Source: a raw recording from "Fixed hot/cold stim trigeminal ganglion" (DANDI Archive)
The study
Two-photon calcium imaging of larval zebrafish while flowing water is warmed and cooled in a fixed sequence, to ask how neurons of the trigeminal ganglion (somatosensory neurons of the head) respond to hot and cold; the description also names the lateral hypothalamus.

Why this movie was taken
It is one of several planes from this fish, each with its own run of the sequence; it was not chosen for its content and may be uneventful. The larva is 6 days old, nac -/-, Elavl3-H2B:GCaMP6s: a nuclear neuronal indicator that brightens as calcium rises. 'vglut' in the file name may mean a second, undocumented label. Single panel, one plane aimed at the trigeminal ganglion; neighbouring brain and ganglia may be included, and no structures are labelled. 0-1073 s, 198 frames, each averaging 5.4 s, so faster events are blurred; 0.434 µm per pixel, field about 167 µm. Water: about 24 °C at start, 20.5 at 87 s, 23.9 at 148 s, 27.7 at 178 s, 30.4 at 233 s, 29.8 at 320 s, 20.7 at 432 s, 19.5 at 512 s, 24.3 at 632 s, 28.9 at 675 s, 29.6 at 730 s, 24.0 at 884 s, 19.5 at 981 s, 26.2 at 1034 s, 26.4 at end. Fixed contrast; motion and bleaching uncorrected; sideways or depth shifts can mimic activity.

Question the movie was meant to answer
Does the fluorescence of any nuclei change with water temperature, which ones and when, and can this be told apart from tissue movement?

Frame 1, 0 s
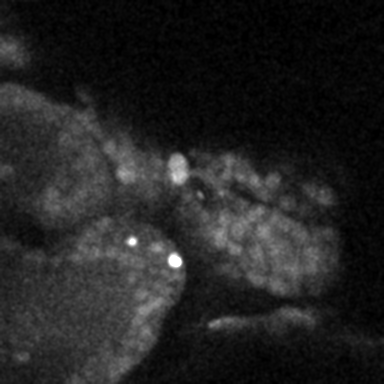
The trigeminal ganglion gathers the cell bodies of neurons that sense touch, heat, cold and irritants on the larva's head. In other work, their free endings branch in the skin, where channels such as TRPA1 and TRPV1 help turn heat and irritants into spikes, and central axons carry these to the hindbrain. Spikes open calcium channels, and calcium reaching the nucleus brightens H2B:GCaMP6s. This nuclear signal rises and decays over seconds, so it reports sustained firing better than single spikes. The coming cooling and warming will test whether separate neurons encode cold, heat, or the change itself.

The ganglion is probably the dense oval cluster of rounded nuclei beside the brain, whose smoothly bounded lobes carry nuclei along their edges and a dimmer, more uniform interior, probably neuropil. Smaller groups of nuclei along the ganglion's outer side may belong to it or to a neighbouring ganglion.

At about 24 °C, most ganglion nuclei share a moderate, fairly even glow, consistent with low resting calcium, with no obvious active subset. A bright pair between brain and ganglion, and two compact, very bright bodies in the brain, could reflect strong expression, high calcium or unhealthy cells; one frame cannot separate these.

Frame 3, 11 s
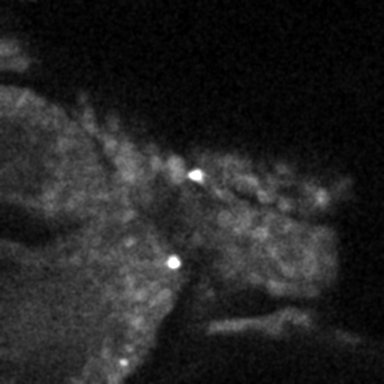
The larva's head has moved relative to the imaging plane, so different cells are now being sampled and the changes cannot be read as firing. Brain and ganglion change together: tissue fills much of the cleft between the two brain lobes, the ganglion's edge next to the brain fades, and its remaining nuclei form a different pattern. Calcium cannot redraw tissue borders, but a depth shift of a few micrometres, about a nucleus's width, could. Settling of the mount or a slow postural change in the larva might cause it.

A very bright body appears beside the bright pair by 5 s and stays, while the pair and the smaller bright body in the brain dim. These are probably cells entering and leaving the plane, though a calcium rise in the new one isn't excluded. A nucleus on the ganglion's outer side also brightens, with the same ambiguity. The bright body at the brain's edge persists through the shift, so it probably spans more depth. Cooling has barely begun, so no thermal response can be inferred.

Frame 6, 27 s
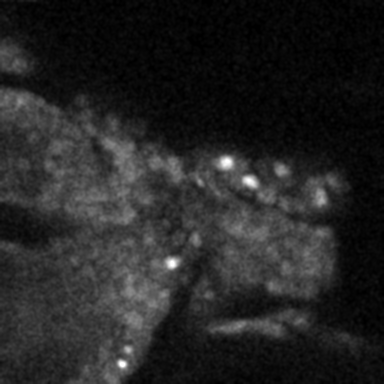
The larva's head is still drifting through the imaging plane, and a few nuclei along the ganglion's outer side brighten at the same time, the first plausible candidates for sensory firing. Drift is clear because the main cluster loses its distinct nuclei and the dark gap between it and the brain grows longer. The very bright body between brain and ganglion falls to about a quarter of its brightness between 16 and 27 s, while the body at the brain's edge dims only slightly. It may be a cell leaving the plane, or one whose calcium is decaying after a burst.

In the outer group, one nucleus brightens by 16 s and holds, a second rises from 22 to 27 s, and a third jumps between those frames where a moderately bright nucleus already lay. Its neighbours barely move or change, so a calcium rise is possible; firing cold-sensitive neurons would look like this as the water begins to cool. Equally, strongly expressing cells could be entering the plane at different depths. A response that returns with the second cooling would favour firing.

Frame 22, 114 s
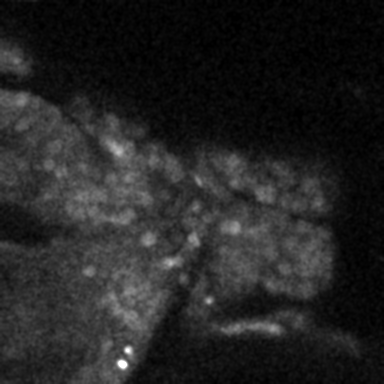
Several neurons in the outer group now look as if they are firing in turn as the water cools and then turns, because their nuclei brighten and dim while the surrounding tissue stays put. From 27 to 98 s the brain outline, the bright body at its edge and the group's borders hold almost steady. The two nuclei brightest at 27 s fade within two frames, the one lit since 16 s peaks at 33 s and is dim by 49 s, and another neighbour is bright from 44 to 54 s; all are quiet by 71 s.

Around the coldest point, a nucleus bright at 27 s brightens again at 87–98 s, beside one that becomes the brightest in the field and lasts to 103 s. At 93 s a nucleus on the oval cluster's far margin flares with them and fades over two frames. Cold-sensitive firing is plausible, with different cells favouring falling or low temperature. Spontaneous bursts aren't excluded, because trigeminal neurons of larval zebrafish can show strong calcium transients without a stimulus (PMC10423815).

The fading by 114 s can't simply be read as recovery on rewarming: from about 103 s brain nuclei change and the edge body blurs, so the plane has shifted again.

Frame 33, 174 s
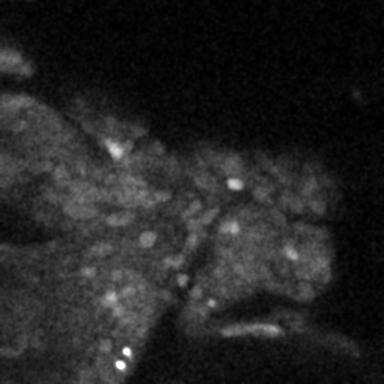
The neurons at the oval cluster's far end brighten together as the water warms past about 25 °C, the first group response that fits heating. Their patch rises within one frame at 158 s, together with a small separate nucleus beside it, then fades over the next three frames. A single nucleus at the patch's near margin remains bright at 174 s. The nuclei along the cleft hardly change from 153 to 158 s, so calcium entry explains the onset better than a depth shift. TRP channels help zebrafish larvae avoid noxious heat (PMC12633415), but whether they open in these cells at this milder temperature is unknown.

The outer group isn't silent during rewarming. At 120 s, near 23.6 °C, the mid-group nucleus that was strongest around the coldest point flares again for one frame, although the plane is shifting then.

Another outer-group nucleus begins to brighten at 169 s and is among the brightest in the field at 174 s. It sits where a nucleus was bright at 44–54 s, during cooling, so it is probably the same cell and not simply warm-sensitive. It may instead fire in spontaneous bouts or respond to change in either direction.

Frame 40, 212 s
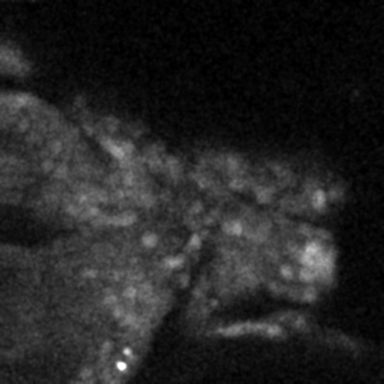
The candidate neurons fire in separate bursts while the water holds close to 28 °C, so steady temperature alone doesn't set their timing. At the oval cluster's far end, many nuclei and the small separate one brighten together at 180 s, just as fast warming ends. They lose most of this by 185 s, stay quiet through 207 s and flare again at 212 s as heating resumes. Landmarks change little at 180 s and only gradually from 207 to 212 s, favouring shared calcium entry over a depth shift. Heating may raise their excitability, while common drive, such as touch or an attempted swim, synchronises them. If they are trigeminal, water flow is a weaker candidate, because in other work these neurons ignored a water jet yet showed strong spontaneous transients (PMC10423815).

The outer-group nucleus lit at 174 s falls dark by 180 s, returns far brighter at 196–202 s and is back near baseline by 212 s. The water barely changes over that second burst, and the same position was also active during cooling, so intermittent bursting fits better than a warm threshold.

A nucleus at the outer group's far end rises from 202 s, but brain landmarks are fading by then, so drift may contribute to it.

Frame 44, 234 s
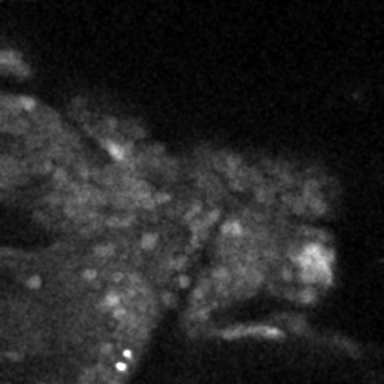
The neurons at the oval cluster's far end keep firing in shared, repeated bursts as the water warms again, from about 28 °C to its peak of 30.4 °C. Their patch dims by 218 s, brightens at 223 s, dims at 229 s and is brightest at 234 s. A steady temperature signal would not alternate like this, so heat may raise excitability while common drive sets the timing, or the bursts may be spontaneous. The falls within one frame are quick for nuclear GCaMP6s, which fits brief bursts but leaves some local tissue movement possible.

The outer group fires less cohesively, if at all: its far-end nucleus fades by 223 s, just as a nucleus mid-group brightens for that frame alone.

By 234 s the cleft-side nuclei have rearranged and new brain nuclei appear, so the plane has moved slightly. This doesn't account for the last flare, because a closely similar arrangement at 174 s came with a dim patch. The cells therefore probably hold more calcium now.

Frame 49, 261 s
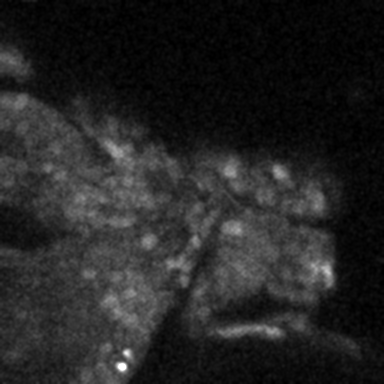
The water now holds near 30 °C, yet the candidate neurons still brighten intermittently, so steady heat alone doesn't explain their timing. The oval cluster's far end is bright at 234 s, dim at 240–245 s, bright again at 251 s and dim by 256 s, leaving a bright rim. The small neighbouring nucleus brightens with the patch at 251 s and fades with it. The brain and cleft-side nuclei look nearly the same at 234, 240 and 245 s although the patch differs greatly, so whole-tissue rocking is a poor explanation and brief shared firing a better one. A strictly local twitch of this free end can't be excluded.

In the outer group, one nucleus flashes at 245 s, is dim at 251–256 s, and returns at 261 s beside a second bright nucleus. It lies where a nucleus peaked at 33 s during the first cooling, so it is probably the same cell, firing in bouts and not selectively in heat.

By 261 s the cleft-side nuclei rearrange and one of the brain's bright pair dims, so the plane is drifting, and responses to heat itself can't yet be assigned in this group.

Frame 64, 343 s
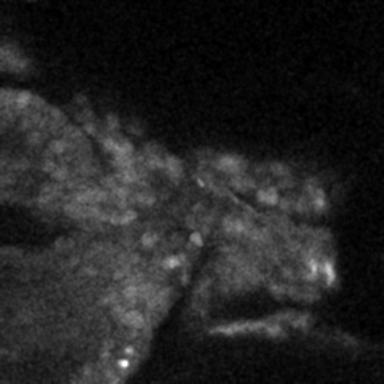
The outer group's neurons fall quiet while the water is still near 30 °C, as expected if their firing adapts to sustained heat, though the end of a spontaneous bout would look the same. Of its two bright nuclei at 261 s, one is dim by 272 s and the other by 278 s. A nucleus on the group's inner margin flares at 272–278 s, at the position that fired at 196–202 s, and a mid-group nucleus flashes briefly at 267 s. A far-end nucleus stays bright to 289 s, then dims. The group remains subdued from 305 to 327 s while the cluster's near-edge nucleus and most cleft-side landmarks persist, so lost focus is a weaker explanation.

The oval cluster's far end keeps a raised glow with two bright bodies that were absent before heating, and flickers more broadly at 289, 300 and 316 s. The small neighbouring nucleus again tends to come and go with it, favouring co-firing.

At 338 s, as cooling begins near 29 °C, a mid-group nucleus more than doubles in one frame while landmarks hold. It is at the position that was strongest around the first cold trough, so an early response to falling temperature is plausible. Its decline by 343 s coincides with a new depth shift.

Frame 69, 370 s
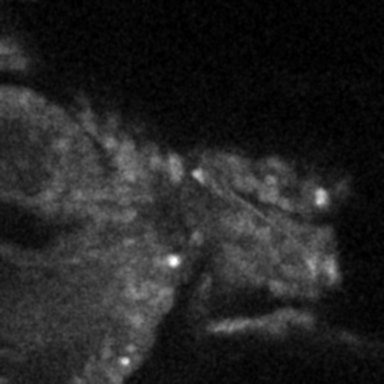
One small cell at the brain-side end of the outer group is the best candidate for firing as the water cools, from about 28.5 toward 26.5 °C. Its body lights up at 354–359 s, drops to near baseline at 365 s and partly returns by 370 s. The head drifts over these frames, but smoothly and in one direction, so it cannot easily switch one cell on, off and on again. It lies where a very bright body appeared at 5–16 s, which supports repeated bursts of one cell. A fall within one frame is quick for nuclear GCaMP6s but possible after a short burst.

The far-end nucleus is less convincing. It brightens steadily from 349 to 370 s, exactly as the bright body beside the cleft becomes more intense and compact, while that body's neighbour and the oval cluster's far-end pair dim. Slow movement through depth is therefore the leading explanation for its rise, though continued spiking could add to it.

The mid-group nucleus that flared at 338 s stays somewhat raised, and another flashes at 365 s, so scattered firing continues in the group as cooling gathers pace.

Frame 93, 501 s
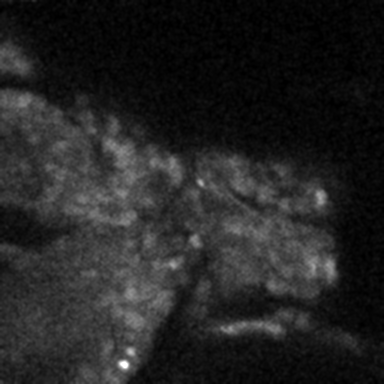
The outer group's neurons fire strongly while the water cools, in the clearest burst so far. At 381 s, near 25.4 °C, a nucleus at the brain-side end saturates and its neighbour flares. At 387–392 s two mid-group nuclei join, as does one at the oval cluster's margin, and by 398 s, near 24 °C, the inner of the mid-group nuclei is at its peak. The cleft-side body and the tissue borders hold nearly still, so calcium entry explains this better than a depth shift. The two mid-group nuclei and the margin nucleus lie within about 1–2 µm of those that lit at 87–103 s, so the same cells probably responded to both coolings.

By 414 s the first responders are dim and an inner-margin nucleus takes over, staying bright to 436 s as the body lit at 370 s flares from 430 to 447 s. One mid-group nucleus remains at 458 s, and the group is quiet on the cold plateau by 479–501 s. Such relay-like activity during falling temperature supports phasic, adapting cold responses, perhaps through different thresholds.

The far-end nucleus stays bright until the cleft-side body fades, from about 440 s, so its change follows depth. Drift also clouds the final quiet.

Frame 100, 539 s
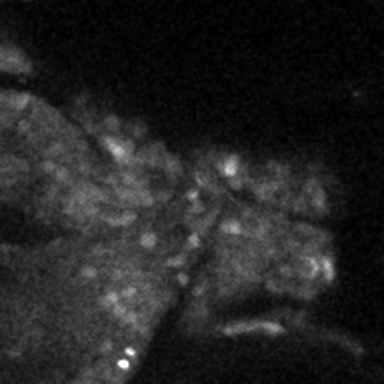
The outer group's neurons stay quiet through the coldest water, near 19.5 °C. One then brightens about 10 s after rewarming begins at 512 s, a candidate response to the turn from cooling to warming or to the cold itself. From 501 to 517 s landmarks hold still, so the silence isn't caused by new movement, which fits adaptation to steady cold. A nucleus toward the group's brain-side end then doubles in brightness at 523 s, near 20.4 °C, and keeps brightening to 539 s, a ramp that continued firing could produce. It does not lie at either of the positions that were bright in the first cold trough, so it is probably a different cell.

Its onset is more convincing than its later growth, because the head is slowly shifting in depth. From about 528 s, several nuclei beside the cleft and in the brain come into view together, the smaller of the brain's bright pair intensifies, and the outer group's far-end nucleus fades. A near-edge nucleus of the oval cluster brightens over the same frames, so it can't be separated from that drift.

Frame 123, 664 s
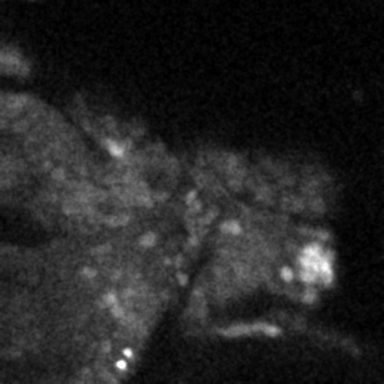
The neurons at the oval cluster's far end fire together as the water warms quickly, reaching about 28 °C. Their patch holds as two bright crescents from 539 to 643 s, begins to glow at 654–659 s, then at 664 s fills with many intense nuclei, and the small neighbouring nucleus lights up with them. A similar mass brightening came at nearly the same temperature in the first warming, so a warm-driven response is now the leading explanation, whether to temperature or its rate of rise. The crescents themselves were absent before the first heating, which suggests lasting raised calcium, or a slow change of the sampled depth.

The cleft-side nuclei shift slightly at 664 s, but similar small rearrangements at 561–583 s left the patch unchanged. This favours calcium entry.

The outer-group nucleus that ramped at 539 s is dark at 561–605 s, bright again at 621 s and dark by 632 s, while surrounding landmarks hold, suggesting intermittent firing and not one response to the turn toward warming. Elsewhere, a nucleus inside the oval cluster and one in the brain flash together at 610 s for a single frame, near a steady 24 °C, so some activity here is unrelated to temperature change. No outer-group nucleus stands out at 664 s.

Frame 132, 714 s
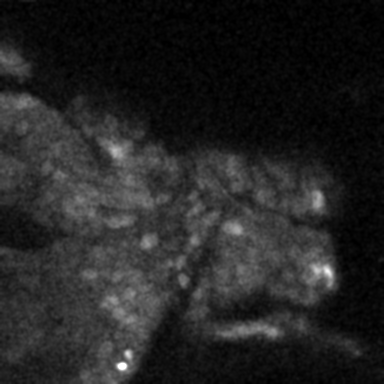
The neurons at the oval cluster's far end burst again as the water nears 29 °C, then quieten while it stays hot, which fits firing driven by the rate of warming or adapting to heat. Their patch stays bright at 670 s, dims at 675 s, refills from 681 s together with its small neighbouring nucleus and is brightest of all at 692 s. By 697 s it has shrunk to a crescent that persists. Fast warming levels off near 675 s, so the last burst outlasts the steepest rise by about 17 s. The dip at 675 s comes with a small depth shift, but landmarks look alike at 692 and 697 s, which favours falling calcium over lost focus for the final drop, although local rocking at this free end could still gate the signal.

A nucleus at the outer group's far end then brightens, faintly at first, clearly by 697 s and strongly at 708–714 s. It becomes brighter than it has been whenever the brain's landmarks looked as they do now, so slower or higher-threshold heat firing is plausible. A far-end nucleus there also rose late in the first warming, though the plane was moving then. The brain's changing pattern and dimming smaller bright body by 714 s leave some depth drift as an alternative.

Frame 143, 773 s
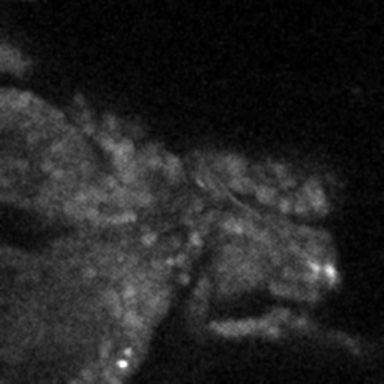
The neuron at the outer group's far end stops firing, or slows sharply, during sustained heat. Its nucleus is brightest near 724 s, weakens slightly by 741 s and has nearly merged with its neighbours by 752 s, while the water is still about 29 °C. The cleft-side nuclei and the oval cluster's near-edge nucleus change little across that drop, favouring falling calcium. A far-end nucleus also dimmed during the first hot plateau, so an adapting heat response is more plausible, though local tissue movement and cell identity remain unresolved.

The oval cluster's far-end neurons don't repeat their mass burst. Nuclei around the two brightest bodies glow weakly at 735 and 752 s, then fade, while the pair persists. The pair was missing at matching planes before the first heating, then lasted through the cold, so it isn't a fixed effect of strong expression. Calcium that stays high after heating, or a slow sideways or depth change at this end, could explain it.

By 773 s the head has drifted in depth: the near-edge nucleus dims, brain nuclei rearrange and a thin strand along the outer group's border sharpens. Apart from a mid-group nucleus that flashes at 757 s, the outer-group nuclei now standing out therefore can't be read as a cooling response.

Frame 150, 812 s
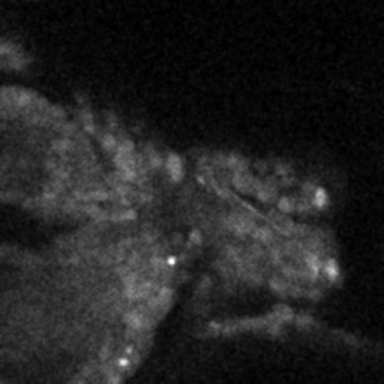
The head's movement through depth dominates as the water cools, to about 26 °C by 812 s, and no clear cooling response can yet be separated from it. The nucleus at the outer group's far end starts to stand out at 784 s, is clearly brighter by 795 s and holds through 812 s. The small body beside the cleft brightens steadily over the same frames into a compact spot, while its neighbours, the brain's bright pair and the oval cluster's far-end pair fade, much as at 354–370 s. Continued spiking in the far-end neuron remains possible, but its rise matches the one seen whenever the tissue took up this depth.

Cooling probably shifts the mount or larva in depth, perhaps by thermal contraction. Contrary to my earlier test, recurrence with a later cooling therefore can't by itself favour firing; a response must also be faster than the drift or out of step with the landmarks.

The outer group shows no such abrupt flare yet. The brain-side nucleus brightening by 812 s follows the drift, and the strong mid-group burst of the previous cooling, which began near 25.4 °C, hasn't reappeared.

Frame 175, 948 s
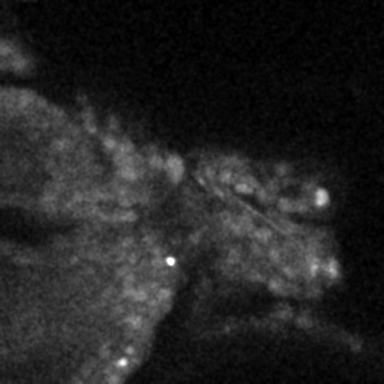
Individual neurons fire one after another during this cooling, more sparsely than in the last one. At 839–850 s, near 25 °C, the nucleus on the oval cluster's far margin triples in brightness and then decays. At 899 s, near 23 °C, a mid-group nucleus of the outer group flares over about three frames, with the margin nucleus glowing again beside it. Both lie within about 1 µm of cells that lit in the two earlier coolings, and landmarks change little or smoothly at those moments, so repeated cooling-related firing is the best explanation. At 915 s the brain-side position that led the previous burst flashes weakly.

A nucleus beside the thin border strand brightens more slowly from about 920 to 948 s, toward 20 °C. It rises in parallel with the compact cleft-side body, so drift contributes, although at 833 s the same body was as compact without this nucleus being bright. The far-end nucleus also dims and recovers with that body, suggesting depth movement. This reversal during continued cooling weakens a simple thermal-contraction explanation.

The oval cluster's far end gives no full burst. It brightens partly at 871–877 s, near 24 °C in slowly cooling water, so its activity isn't confined to warming.

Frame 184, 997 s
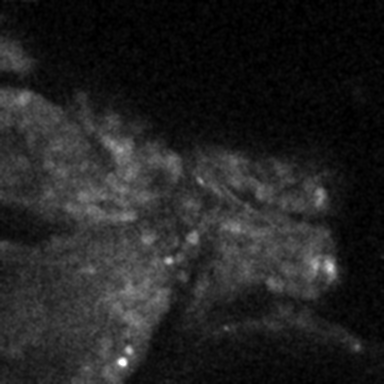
The outer group falls nearly quiet before and during the coldest water, but the head is shifting in depth, so how much of this is neurons ceasing to fire is unclear. The brain-side nucleus beside the strand dims only slightly by 959 s and more by 964–970 s, in step with the compact cleft-side body. Its fading therefore can't be separated from drift. A clearer event is a weak flash at 975 s at the brain-side position that led the previous cooling's burst, lasting about two frames while landmarks change smoothly. This could be one last cold-evoked or spontaneous burst near 19.6 °C.

Through 997 s the cleft-side body fades as its neighbours appear, and the smaller of the brain's bright pair is brighter than at 948 s. The outer group's far-end nucleus dims steadily alongside, so this isn't clear evidence of cold silencing. The oval cluster's near-edge nucleus also brightens, repeating much of the set seen around 528–539 s. Movement linked to the water cycle, perhaps with a lag, is the better explanation for both these near-edge brightenings.

The oval cluster's far-end pair changes little, and there is no mass burst early in rewarming, at about 21.5 °C.

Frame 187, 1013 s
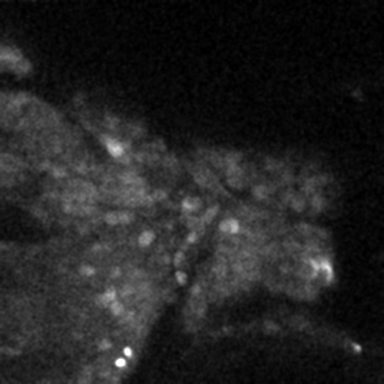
The head keeps moving in depth as the water rewarms rapidly, to about 24.6 °C, and no clear thermal response can be separated from that movement. The compact cleft-side body fades steadily to almost nothing by 1013 s as a row of neighbouring nuclei comes into view along the cleft. The outer group's border strand and far-end nucleus fade as the brain's smaller bright body intensifies. Such coordinated gains and losses fit tissue passing through the plane, mostly by 1008 s.

The oval cluster's near-edge nucleus sharpens into a close pair, and a patch at the brain's outer border condenses into one bright body. Both follow the same course, so their brightening is probably not firing.

The cluster's far-end pair becomes two joined crescents, as before the second warming's burst. Different cells or depths may therefore underlie what I called a persistent pair. No mass burst occurs yet, although the water is warming at about 0.2 °C per second, faster than in either earlier warming. A high rate alone is therefore not enough; these neurons may also need warmer water.

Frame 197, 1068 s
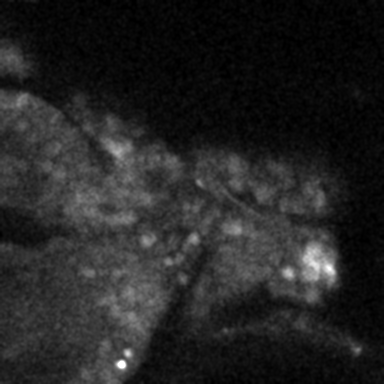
The neurons at the oval cluster's far end probably fire together again, a burst in the third warming. Their two joined crescents hardly change through 1062 s, then at 1068 s many intense nuclei fill the patch and the small neighbouring nucleus shines with them. A faint nucleus near that neighbour's position at 1040 s suggests the cell was already in or near the plane, which favours calcium entry.

The head shifts in depth mostly before this: from about 1046 to 1062 s the border strand emerges and the near-edge nucleus, the cleft-side nuclei and the brain's smaller bright body fade. From 1062 to 1068 s those landmarks change only slightly while the patch more than doubles, so drift is a poor explanation, though not excluded.

The timing argues against a fixed threshold. The water had already reached 26.2 °C at 1034 s without a burst, slipped back to 25.1 °C by 1061 s, and had just begun to warm again when the cells flared, near 26 °C. A response to the turn toward warming, helped by excitability left from the preceding heating, fits; shared spontaneous drive that happened to fall here remains possible.

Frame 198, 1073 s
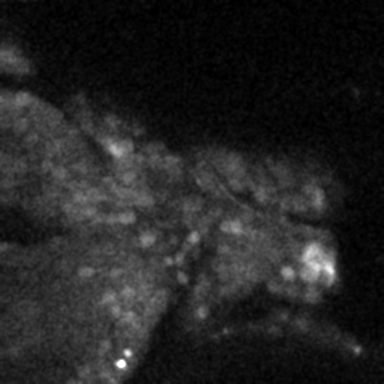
The neurons at the oval cluster's far end keep their raised calcium as the recording ends, with the water warming to 26.4 °C. Their patch of intense nuclei holds almost unchanged into a second frame, while the small neighbouring nucleus dims slightly. The head is meanwhile still shifting in depth: the border strand fades, the near-edge nucleus separates into a close pair, and a nucleus appears at the cluster's brain-side end, beside the cleft. Because the patch persists through this small shift, real firing becomes more likely, and nuclear GCaMP6s would be expected to stay bright this long. That new nucleus arrives with the shift, so it is probably not a response.

Across the run, this group's mass brightening recurs in all three warmings and is absent in the coldest water, with only a partial flare at 871 s during a cooling. That makes it the best warm candidate, although its timing follows neither temperature nor heating rate simply. Neurons in the outer group and on the oval cluster's margin flared in or just after all three coolings, strongly in the first two and sparsely in the third, at recurring positions. They are the best cooling candidates, although some also fired at other times.

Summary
Trigeminal neurons convert skin temperature into spikes, and sustained firing lets calcium brighten H2B:GCaMP6s in their nuclei. Here the larva's head moved through the plane within the first 27 s and drifted repeatedly afterwards, partly in step with the water cycle, so some nuclei simply came and went with depth.

Against that slow drift, two kinds of abrupt brightening stand out. Neurons in the outer group, and one on the oval cluster's margin, flared one after another in or just after each cooling: 27–103 s, most strongly 381–447 s, and sparsely at 839–850 and 899 s. They were quiet on the coldest plateau near 479–517 s, as expected if their firing adapts.

Neurons at the oval cluster's far end brightened together in all three warmings: from 158 s with bursts to 251 s, 664–692 s and 1068–1073 s. They fired as irregular bursts, mostly while the water was warming or shortly after, and faded in sustained heat. Which cluster is trigeminal remains uncertain.

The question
Yes for some nuclei, within limits. Slow changes in the near-edge nucleus and the cleft-side body are almost fully predicted by the pattern of brain landmarks, and the outer group's far-end nucleus largely follows them, so these are mainly movement. The rapid flares are not: the same landmark pattern occurs at other times without them.

The best cooling candidates are the margin nucleus (93, 392, 844 s) and a mid-group nucleus (87–103, 338, 387–398, 899 s), each returning within about 1 µm. The mid-group cell also flashed briefly in rewarming and heat, so its preference isn't exclusive. The far-end block is the best warm candidate. Two other planes of this larva show the same block bursting in the first two warmings, at different moments, and it flares weakly in the third in only one of them. In another larva a few nuclei of a similar cluster also flare in each warming. Neither a fixed threshold nor heating rate explains the timing: at 1013–1034 s faster warming to 26.2 °C gave no burst. An inner-margin nucleus active in both cooling (44–54 s) and heat (174, 196–202, 272 s) is not temperature-selective. Single flashes without recurrence, such as 610 s, remain unexplained, since trigeminal neurons also show strong spontaneous transients (PMC10423815).

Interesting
1. The far-end neurons brighten as a block with one small separate nucleus (180, 664, 1068 s). They could share a peripheral target or a common drive. Confidence is moderate that they fire together, because landmarks hold still and neighbouring planes show it too, and low on why; falls within one frame leave a local twitch possible. Fast volumetric imaging with a stable second label, and tail recording to detect swims, would test this.

2. Two bright bodies at that far end were absent before the first heating but remained, waxing and waning, ever after, even in the cold. They may be cells left with raised calcium, or cells brought in by a slow local shift. Confidence that they appeared is high, and on the cause low. A recording without heating, with depth tracked, would separate these.

3. Outer-group neurons took turns during cooling at 381–447 s, which could mean staggered thresholds or different adaptation rates. Confidence is high that they fired and low that cooling set the order, because the order did not repeat in full. Repeated cooling ramps at several rates, with the same nuclei tracked and constant-temperature controls, would show whether it returns.

4. A thin strand runs between the outer group and oval cluster (501, 812 s; faint at 1073 s). A nuclear indicator shouldn't fill an axon, so it could be a nerve fibre carrying the suspected vglut label, or a flattened sheath cell nucleus seen edge-on. I am confident it exists but not of its identity. Staining for axons and glia, plus a check of the genotype, would settle this.

